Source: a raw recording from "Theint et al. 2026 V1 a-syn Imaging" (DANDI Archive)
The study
Lewy body dementias involve alpha-synuclein aggregates in cortical neurons and impaired visual perception. Thy1-jRGECO1a mice were injected in primary visual cortex (V1) with alpha-synuclein pre-formed fibrils, which seed aggregates, or a control solution, then imaged awake through a cranial window over the following months. The collection was made to ask how this pathology affects spontaneous and visually evoked neuronal activity.

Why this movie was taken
It is one of many recordings, not chosen for its content, and may be uneventful. Mouse 432, awake and head-fixed, faces a black screen 4 months after injection; the file does not say which injection it received. Two-photon imaging, upper layers of V1, 98 µm deep. jRGECO1a brightens in neurons and their processes when they fire; it does not report aggregates. Left: fluorescence. Right: rise above baseline (dF/F against each pixel's 30th percentile, black 0% to white +86%, smoothed); faint flickering grain is photon noise. 150 frames, 0 to 59.6 s, each averaging 4 raw frames (10 Hz), so 0.4 s apart; pixels 1.1 µm. Excerpt of raw frames 560-1159 of 3000. Rigidly aligned; motion in depth remains; bleaching uncorrected.

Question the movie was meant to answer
Without a patterned visual stimulus, which cells or processes change in brightness, when, how often, and separately or together?

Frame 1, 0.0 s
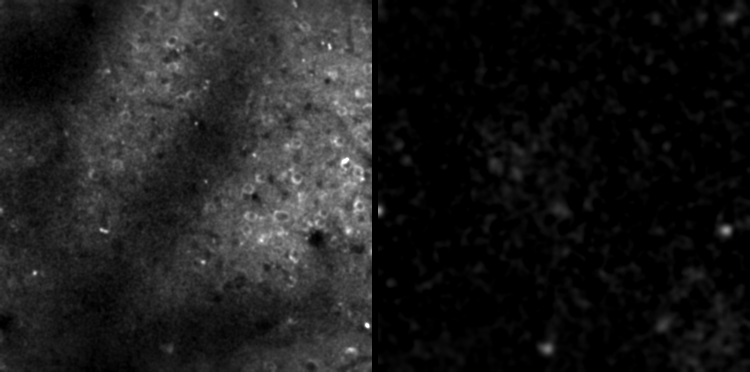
Excitatory neurons of upper V1 are mostly near their resting calcium level in this first frame, with only a few separate spots raised. The tissue lies near the border of layers 1 and 2. A densely labelled patch and a sparser one lie on either side of a central shadow; a second shadow runs below them. Cell bodies appear as rings because jRGECO1a fills the cytoplasm and largely spares the nucleus, and the haze between them is neuropil, the mesh of dendrites and axons. The dark bands are probably shadows of surface vessels; small dark holes may be unlabelled cells or vessels in cross-section.

When a neuron fires, calcium enters through voltage-gated channels, binds the indicator and brightens it within tens of milliseconds. In Thy1-jRGECO1a visual cortex the response then halves in about 0.11-0.18 s [PMC6181368], so a cell can fall steeply between frames 0.4 s apart once spiking stops. In awake cortex without patterned input, recurrent circuits and arousal or movement still drive firing, often sparse in layer 2/3. The recording asks whether such activity is isolated or shared; alpha-synuclein pathology could alter it, but this animal's injection is unknown.

At this moment, a compact spot at the outer edge of the dense patch, a dim cell-sized profile near the lower shadow and a spot at the border on the sparse side stand above baseline. They probably mark active cells or processes, already raised when the excerpt begins. Steadily bright puncta need not be firing: jRGECO1a can accumulate in lysosomes.

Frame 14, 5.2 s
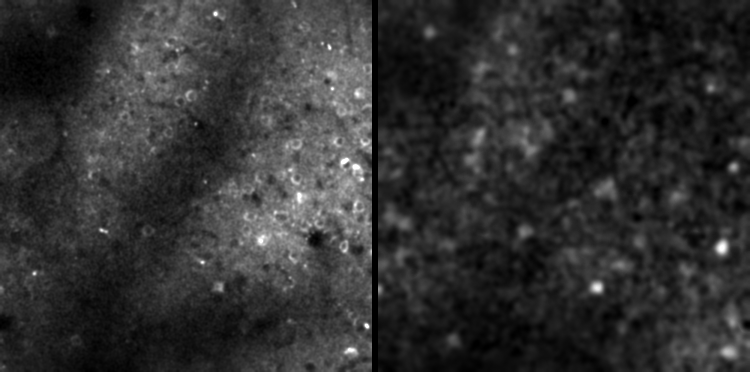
Different neurons rise in turn, and few stay raised for more than a frame or two, which fits sparse firing more than one sustained population burst. The three spots noted at the start fade, though the one at the outer edge of the dense patch rises again at 3.2 and 4.4 s. Three neighbouring spots in the sparse patch rise together at 0.8 s and are down by 1.6 s. At 2.0 s a cell beyond the lower shadow and one near the field border above the dense patch flare together, both by more than 75%. A cell at the edge of the sparse patch peaks at 3.2 s. A cell below the dense patch is strong at 3.6 s, near baseline at 4.4 s and strong again at 5.2 s, while a ring-shaped cell near the upper end of the central shadow stands out at 4.4 s. These on-off changes suit a fast indicator following separate short bouts.

By 5.2 s a different cell at the dense patch's outer edge is brightest, and neuropil is raised across both patches, about 13% above the field's usual level. Vessel shadows, static puncta and most resting cells keep their outlines through this rise, and the puncta do not brighten with it, so neither depth movement nor illumination explains it well. Shared synaptic and axonal activity, perhaps with arousal or movement, is more likely.

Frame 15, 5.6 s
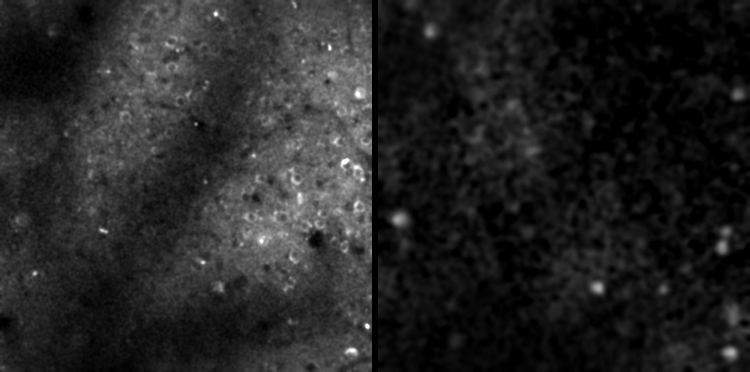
Activity is now confined to a few scattered cells, while the neuropil signal across V1 falls by more than half within 0.4 s, most of all on the dense-patch side. The cell below the dense patch and the bright cell at its outer edge both stay raised but dim, as expected while calcium is cleared and jRGECO1a releases it after firing. Just beside the latter, the compact profile that was raised at 0.0 and 3.2 s stands out again, and a dim, ring-shaped cell far over on the sparse side rises from a faint patch to a clear spot. These cells are far apart and change in different directions, which fits separate firing better than one shared burst.

The steep fall in neuropil is within the speed of this indicator, which halves in under 0.2 s in this mouse line [PMC6181368]. Resting cells and static puncta remain where they were; a few faint rings beside the central shadow dim, as small calcium changes in those cells could produce. The brief haze at 5.2 s was therefore probably a short shared rise in neuropil calcium that ended as quickly as it began.

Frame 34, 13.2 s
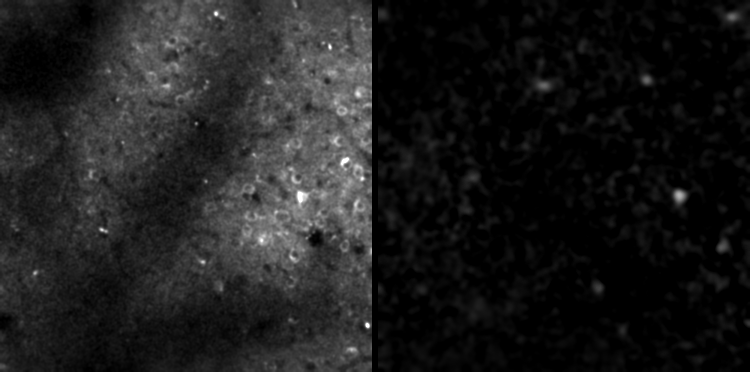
Activity alternates between small groups and isolated neurons. At 6.0-6.4 s the border cell above the dense patch, one in the upper sparse patch, the cell below the dense patch and another near the upper border rise within two frames. At 7.6 s a neuron at the edge of the dense patch, beside the central shadow, then brightens strongly while its surroundings stay dark. It stays high until 8.8 s, longer than the indicator's own decay, so it probably fired repeatedly; it is nearly down by 9.2-9.6 s.

At 10.8 s several well-separated neurons are high together, including the border cell, the cell below the dense patch and one next to the earlier responder. Neuropil rises on the dense-patch side and little on the other, so input may have reached that side more. Members end separately: some are down in 0.4 s, while the cell below the patch stays strong to 11.6 s. At 12.0 s two different cells, one in each patch, rise with field-wide neuropil. Common input or arousal could produce such clusters. By 13.2 s the field is quiet, and a neuron inside the dense patch brightens.

Tissue landmarks keep their contrast throughout, so these sequences probably reflect firing.

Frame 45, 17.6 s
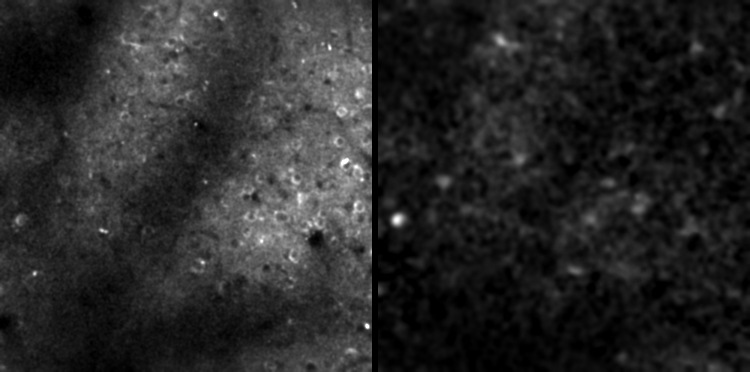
Small, changing sets of V1 neurons keep firing in brief bouts. At 13.6 s the border cell above the dense patch and the cell below the patch flare in the same frame, far apart, against low neuropil. The border cell holds through 14.0 s, when a neighbour joins it; both are down by 14.4-14.8 s. The neuron inside the dense patch is back near baseline by then.

The cell below the dense patch rises yet again at 15.6 s. At 16.0 s several separated cells are moderately raised, including the ring next to the neuron beside the central shadow, and others follow at 16.4 s. All are near baseline by 16.8 s as neuropil also falls. This is a second, weaker candidate for shared activity, and its end fits rapid calcium clearance.

The cell far over on the sparse side, probably the one seen at 5.6 s, climbs from 16.8 s to a peak at 17.2 s and holds it at 17.6 s, as expected if spikes add calcium about as fast as it is cleared. A cell at the border above the dense patch also flares at 17.2 s. At 17.6 s a thin process, probably a dendrite, stands out in the sparse patch while neuropil rises across both sides, so shared input is plausible.

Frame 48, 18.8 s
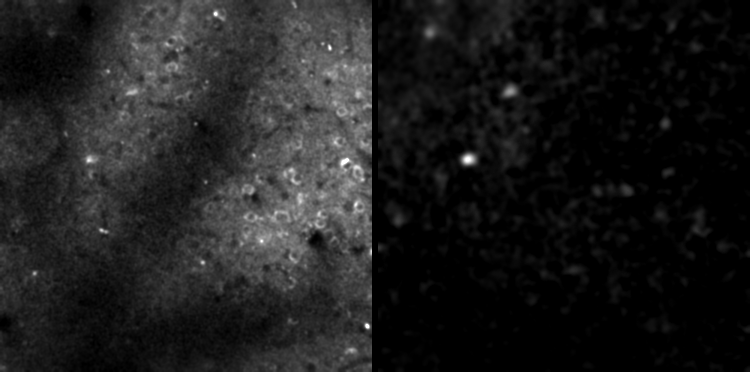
Activity moves among single cells and processes, mostly in the sparse patch, with no group response. The cell far over on the sparse side is still strong at 18.0 s, falls to a modest level by 18.4 s and a faint trace by 18.8 s, a graded decline over three frames as expected when firing stops and calcium is cleared. The thin process seen at 17.6 s fades by 18.4 s. A cell near the upper end of the central shadow peaks at 18.0 s and is nearly down two frames later.

A compact profile at the edge of the sparse patch then appears at 18.4 s and strengthens at 18.8 s while neuropil falls sharply around it. Its rise against the falling field favours local firing, probably in a small cell or a dendrite. A nearby ring is raised only at 18.4 s, and a short process elsewhere in the patch only at 18.8 s; one-frame rises like these could be single short bouts, because the indicator clears between frames. Static puncta and other resting cells do not change with them, which leaves movement in depth little role.

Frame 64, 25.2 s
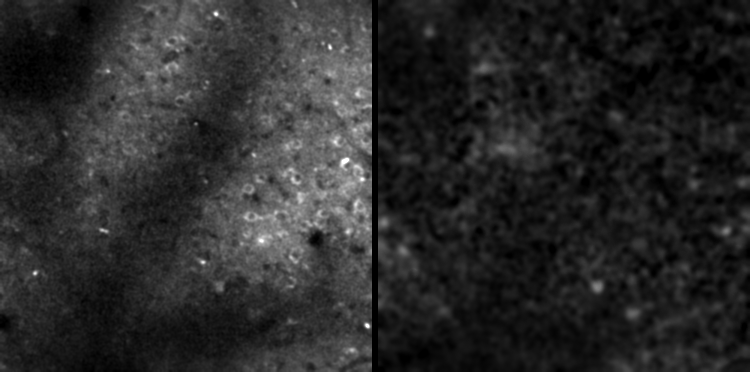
Separate V1 neurons keep firing in short bouts, with no strong group response. The compact sparse-patch profile from 18.8 s declines over 19.2-19.6 s and is gone by 20.0 s, when the border cell above the dense patch fills brightly and another lights up below it. At 20.4 s the border cell peaks and the cell below the dense patch rises with it, as these two also did at 13.6 s. By 20.8 s the border cell is dim and the other still moderate, in an otherwise dark field. The cell below the patch is down by 22.0 s, then flares strongly and almost alone at 24.8 s and is already half down at 25.2 s, making it the most persistently recurring cell so far.

A spot at the edge of the sparse patch is faint at 22.0 s, strongest at 22.8 s against the dark field, broader and dimmer at 23.6-24.0 s, and gone by 25.2 s. Its blurred later outline suggests dendrites or a cell just out of focus.

Neuropil is lowest at 22.8 and 24.4 s. By 25.2 s it has jumped by about 10% of field brightness within one frame, on both sides, while few cells are active. Static puncta do not brighten with it, so shared synaptic or axonal input is the likelier cause.

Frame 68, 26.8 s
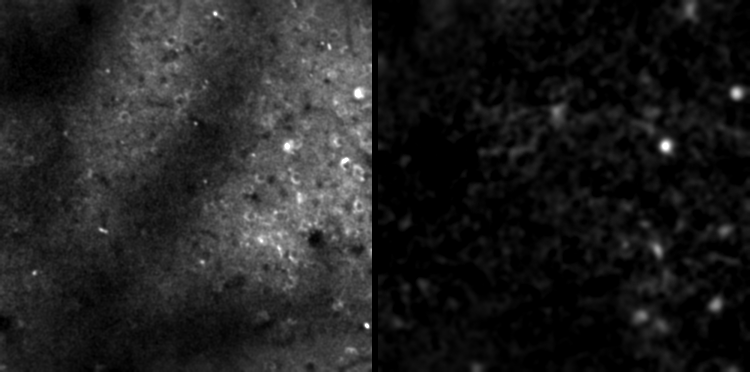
Several well-separated V1 neurons fire close together, the clearest group response so far, but they start in a staggered order rather than as one synchronous burst. A cell just above the dense patch fills brightly at 25.6 s and stays raised through 26.8 s, suggesting repeated spiking. By 26.0 s a cell at the border on the sparse side, not the one that peaked at 17.2 s, is also strong, with the recurrent profile at the outer edge of the dense patch and a cell below the patch. The border cell above the dense patch starts rising then, but peaks at 26.4 s, so its calcium probably built up over several spikes.

Neuropil is raised across both patches from 25.2 to 26.4 s, among the broadest rises so far, and leads the cells by about one frame. This makes a brief common drive, perhaps arousal or movement, plausible; the staggered peaks suggest it recruited cells at different times. Independent bouts could still have joined in.

By 26.8 s neuropil has fallen by more than half and the sparse-side cell is near baseline. The two bright cells above the dense patch remain high through this fall, so their calcium outlasts the shared rise.

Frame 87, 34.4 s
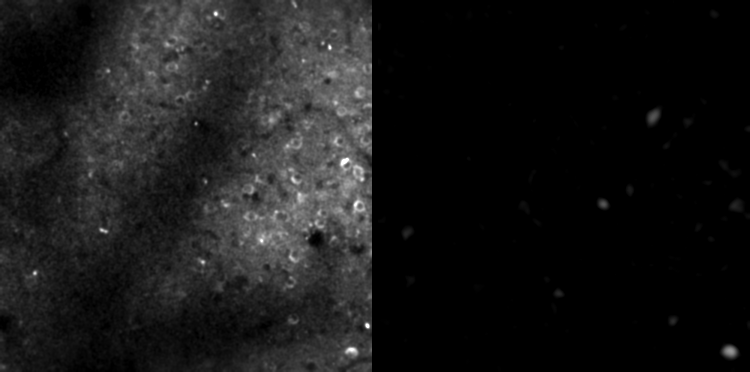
One neuron behaves differently from the short bouts around it: the cell just above the dense patch stays strong from 25.6 to 30.0 s, drops to a low level at 30.8-31.6 s, then rises again in separate bouts at 32.0 and 32.8-33.2 s. jRGECO1a decay cannot span this, so it probably kept spiking, first almost continuously and then in bursts. By 33.6 s it has largely fallen.

Other cells take shorter turns: two cells on the far sparse side across 28.0-29.2 s, one near the upper end of the central shadow at 29.2-29.6 s, then several separated cells at 30.4 s, led by the compact profile at the sparse-patch edge, which built up from 29.2 s. Most are down by 30.8 s. Neuropil rises with this set, a possible shared event.

At 33.6 s at least four separated cells flare in the same frame against dark neuropil: the cell beyond the lower shadow, one beside the central shadow, one well above the dense patch and one in the lower shadow with short processes on either side, probably dendrites. At 34.4 s the field drops by about 7% to its darkest, and these cells dim with it. Resting rings and puncta stay sharp, so this looks like neuropil and somatic calcium falling, not a change of focus.

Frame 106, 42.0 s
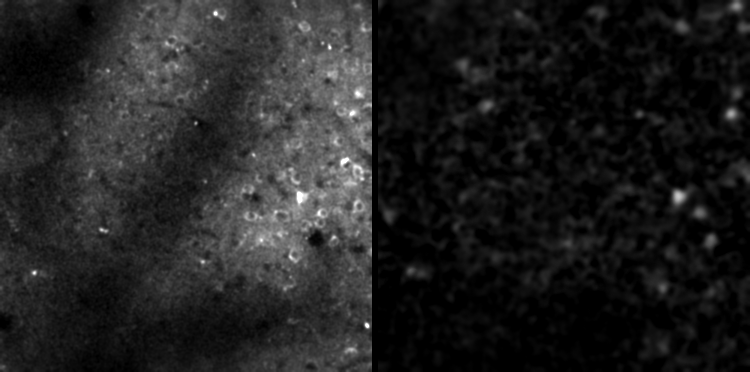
V1 neurons return to brief, mostly separate bouts, and no cell stays strongly raised as the one above the dense patch did earlier. A cell in the sparse patch brightens alone at 34.8 s. The neuron beside the central shadow, probably the 7.6-8.8 s responder, is moderately raised at 35.6 s and flares at 40.8 s, when neuropil around it is low. That contrast supports renewed spiking.

At 36.8 s several separated cells rise together with little neuropil, led by a cell well above the dense patch and including the one beyond the lower shadow. This is another candidate for shared drive, but the members then diverge: the leader halves in one frame and is nearly down by 38.0 s, while a cell near the border above the dense patch goes from faint to strong at 38.4 s. The recurrent cell below the patch rises from 39.2 s and peaks at 39.6 s, as a cell at the outer edge of the dense patch fades.

At 40.8 s neuropil is raised mainly in the sparse patch, probably from local input. By 42.0 s a neuron inside the dense patch fills brightly, probably the 13.2 s responder, with weaker rises in nearby cells.

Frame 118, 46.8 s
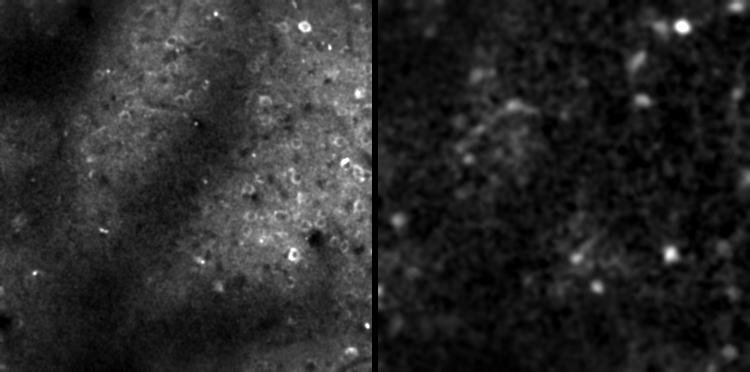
V1 neurons go from scattered weak firing, through a quiet moment, into another group rise. The neuron inside the dense patch peaks at 42.4 s and falls steeply by 42.8 s, as expected if its burst had ended. The neuron beside the central shadow is then moderately raised, with a short process that is probably its dendrite. At 43.6 s a cell at the outer edge of the sparse patch brightens alone and is down to a faint trace by 44.4 s, while the cell beyond the lower shadow flares at 44.0 s.

Almost everything is near baseline at 45.2 s. The next group then builds in steps: a cell at the upper border is strong at 46.0 s, others follow at 46.4 s as neuropil rises, and by 46.8 s a neuron near the upper border and one low in the dense patch have brightened strongly around their dark nuclei. The cell far over on the sparse side, the recurrent one below the dense patch and a thin process in the sparse patch, probably a dendrite, are raised too. Neuropil lifts on both sides, brightest around that process, so shared drive that recruits cells over about 0.8 s is plausible. Neighbouring resting cells and static puncta stay in place, so the process probably brightened with calcium.

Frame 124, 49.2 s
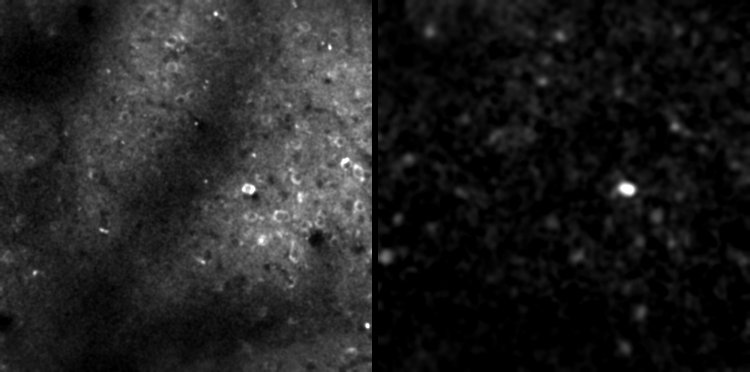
V1 activity returns from the group rise to separate, brief bouts in single neurons. The 46.8 s group falls within 0.4 s: the bright neuron near the upper border and the one low in the dense patch drop by roughly half, and the thin sparse-patch process nearly disappears. This is no faster than jRGECO1a clears in this mouse line, where responses halve in under 0.2 s [PMC6181368], so an end to firing is sufficient.

At 47.6 s a neuron near the upper end of the central shadow fills brightly against dark surroundings, then fades over about 0.8 s, as expected after a short burst. The cell far over on the sparse side peaks again at 48.0-48.4 s and declines slowly, so it probably kept firing. Neuropil is raised most at 48.0 s, more in the sparse patch than the dense one and without a matching group of strong cells, so local input could explain it.

The neuron beside the central shadow rises moderately at 47.6 s, subsides, then flares at 49.2 s while neuropil is low. It is probably the 8.0 and 40.8 s responder, and its isolated, large rise favours renewed spiking.

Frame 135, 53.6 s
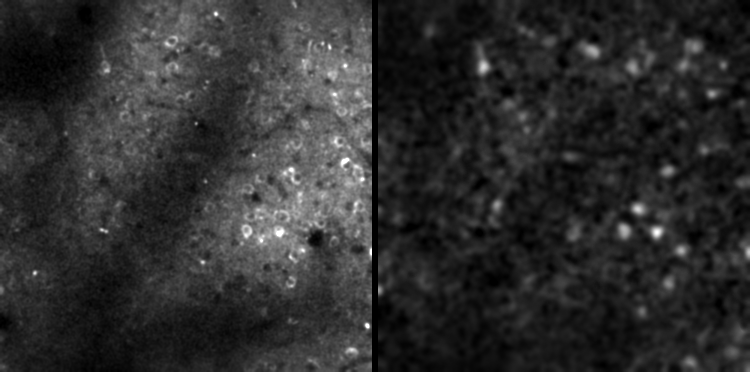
V1 neurons go from repeated bouts in one cell to another broad group rise. The neuron beside the central shadow is still strong at 49.6 s, nearly down at 50.0 s, raised again at 50.4-50.8 s, lost by 51.2 s and strong a third time at 52.4 s. These look like three separate bursts about 1-2 s apart, set against low neuropil at 50.0 and 52.0 s. The cell beyond the lower shadow brightens at 50.8 s, one near the upper end of the central shadow at 51.2 s and one near the border above the dense patch at 52.8 s, each briefly. At 53.2 s two neighbours near the upper end of the central shadow flare together.

By 53.6 s three neighbours in the dense patch, several cells near the upper border and one at the edge of the sparse patch with a thin process, probably its dendrite, are raised together, with field-wide neuropil about 11% above its usual level. More separated cells start in this one frame than in any earlier one, so shared drive, perhaps arousal or movement, is plausible. The sparse-edge cell is probably the 3.2 s responder. Static puncta and resting cells keep their positions and contrast, so calcium in somata, dendrites and neuropil probably rose together.

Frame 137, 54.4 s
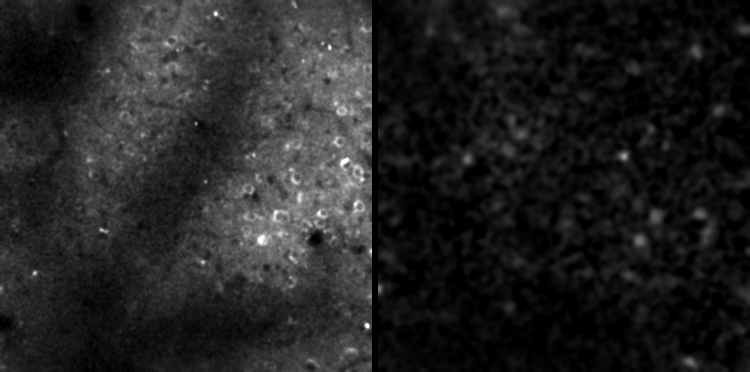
The V1 group rise breaks up within 0.4 s, leaving a few moderately raised cells in neuropil that falls by about half. By 54.0 s the three dense-patch neighbours have lost roughly half or more of their rise, and the sparse-edge cell has dimmed while its process has disappeared. Firing in them has probably stopped: in this mouse line jRGECO1a responses halve in under 0.2 s [PMC6181368], so one 0.4 s frame is enough for such a drop. By 54.4 s the three neighbours are back near their resting brightness, with static puncta and other cells unchanged, so the 53.6 s rise still reads as a brief, shared calcium event.

The neuron at the patch edge beside the central shadow, probably the recurrent responder, is moderately raised at 54.0 s as the group falls, and near baseline at 54.4 s although its ring remains visible, which fits a short, separate bout. A cell low in the dense patch is then moderately raised, and a small profile at the patch's upper edge also appears; both probably mark weak, separate firing.

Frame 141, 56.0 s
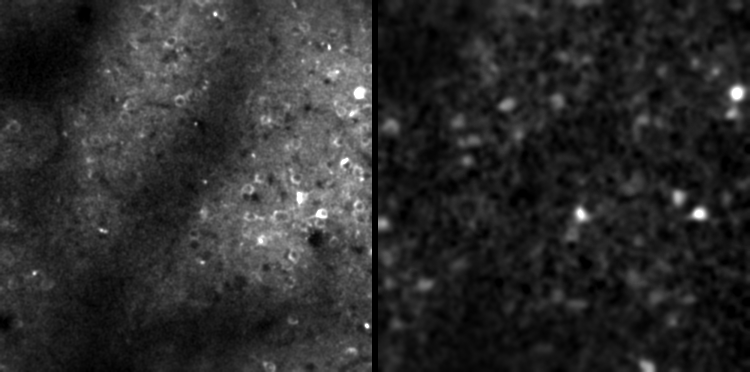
V1 neurons pass through another near-silent moment, then recruit a new group in stages. At 54.8 s the whole field is about 6% below its usual level, with signal left mainly in the recurrent neuron below the dense patch. The recurrent neuron beside the central shadow then flares at 55.2 s against low neuropil, weakens at 55.6 s and is down by 56.0 s although its resting ring persists, which supports another short spiking bout.

Neuropil rises strongly across both sides at 55.6 s, by more than 8% of field brightness, while cells are only weakly to moderately raised. By 56.0 s the border cell above the dense patch fills intensely, and two neighbours inside the dense patch brighten, one strongly; all three are known from earlier bouts or visible at rest. A small profile at the patch edge near the central shadow also becomes strong. It was moderately raised at 46.0-46.4 s, so renewed firing is likely even though it has little resting outline.

Neuropil thus leads the strong cells by about one frame, as it did near 25 s, which makes a common drive plausible. Static puncta do not follow the rise, so movement in depth is unlikely to produce it.

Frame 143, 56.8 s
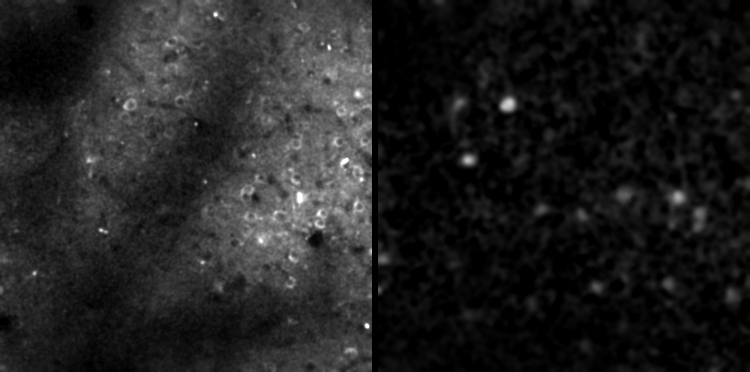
The 56.0 s group turns over in sequence, as neurons that fired first clear their calcium while others peak later. The border cell above the dense patch is still strong at 56.4 s and drops to a modest level by 56.8 s. Its dense-patch partner and the patch-edge profile fade over the same two frames, a decline that fits jRGECO1a clearance after short bursts.

At 56.4 s the second dense-patch neighbour, already raised at 56.0 s, flares strongly. Its soma is angular and short processes brighten with it, so it is probably a pyramidal neuron whose spikes also raise calcium in its proximal dendrites. It is probably the 13.2 and 42.0 s responder. By 56.8 s the soma is dimmer and the processes are lost. The compact profile at the sparse-patch edge, active at 18.8 and 30.4 s, also peaks at 56.4 s, then weakens.

By 56.8 s neuropil is low across the field, and a ring-shaped cell in the sparse patch becomes the strongest signal. It was already raised at 56.0-56.4 s and occupies one of the three positions that rose at 0.8 s, so its late peak probably reflects further spiking.

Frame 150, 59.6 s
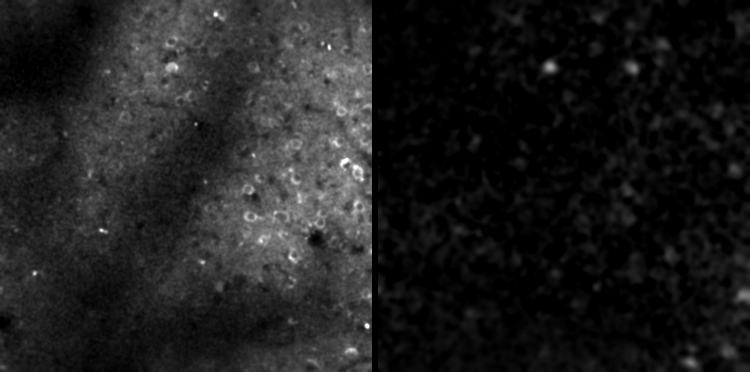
V1 neurons pass through another quiet spell, then fire one after another rather than as a group. The dense-patch pyramidal-like neuron keeps dimming, from moderate at 56.8 s to faint at 57.2 s, as expected when calcium clears. The sparse-patch ring cell also falls sharply at 57.2 s but stays slightly above its resting brightness, so fast clearance after firing explains it. Neuropil is near its floor from 57.6 to 58.4 s; within that quiet a single cell below the dense patch flares at 58.0 s and is gone in the next frame.

A cell near the upper end of the central shadow then brightens at 58.8 s and is faint by 59.2 s. It was also raised at 35.6, 51.2 and 53.6 s, so another short bout is likely although it has little resting outline. At 59.2 s a neighbour in the sparse patch fills intensely around its dark nucleus, then dims by 59.6 s with its soma still sharp, which favours a short spiking burst. A cell near the border beyond the lower shadow also peaks at 59.2 s. Neuropil stays low, so these look like separate bouts, and the excerpt ends without clear shared drive.

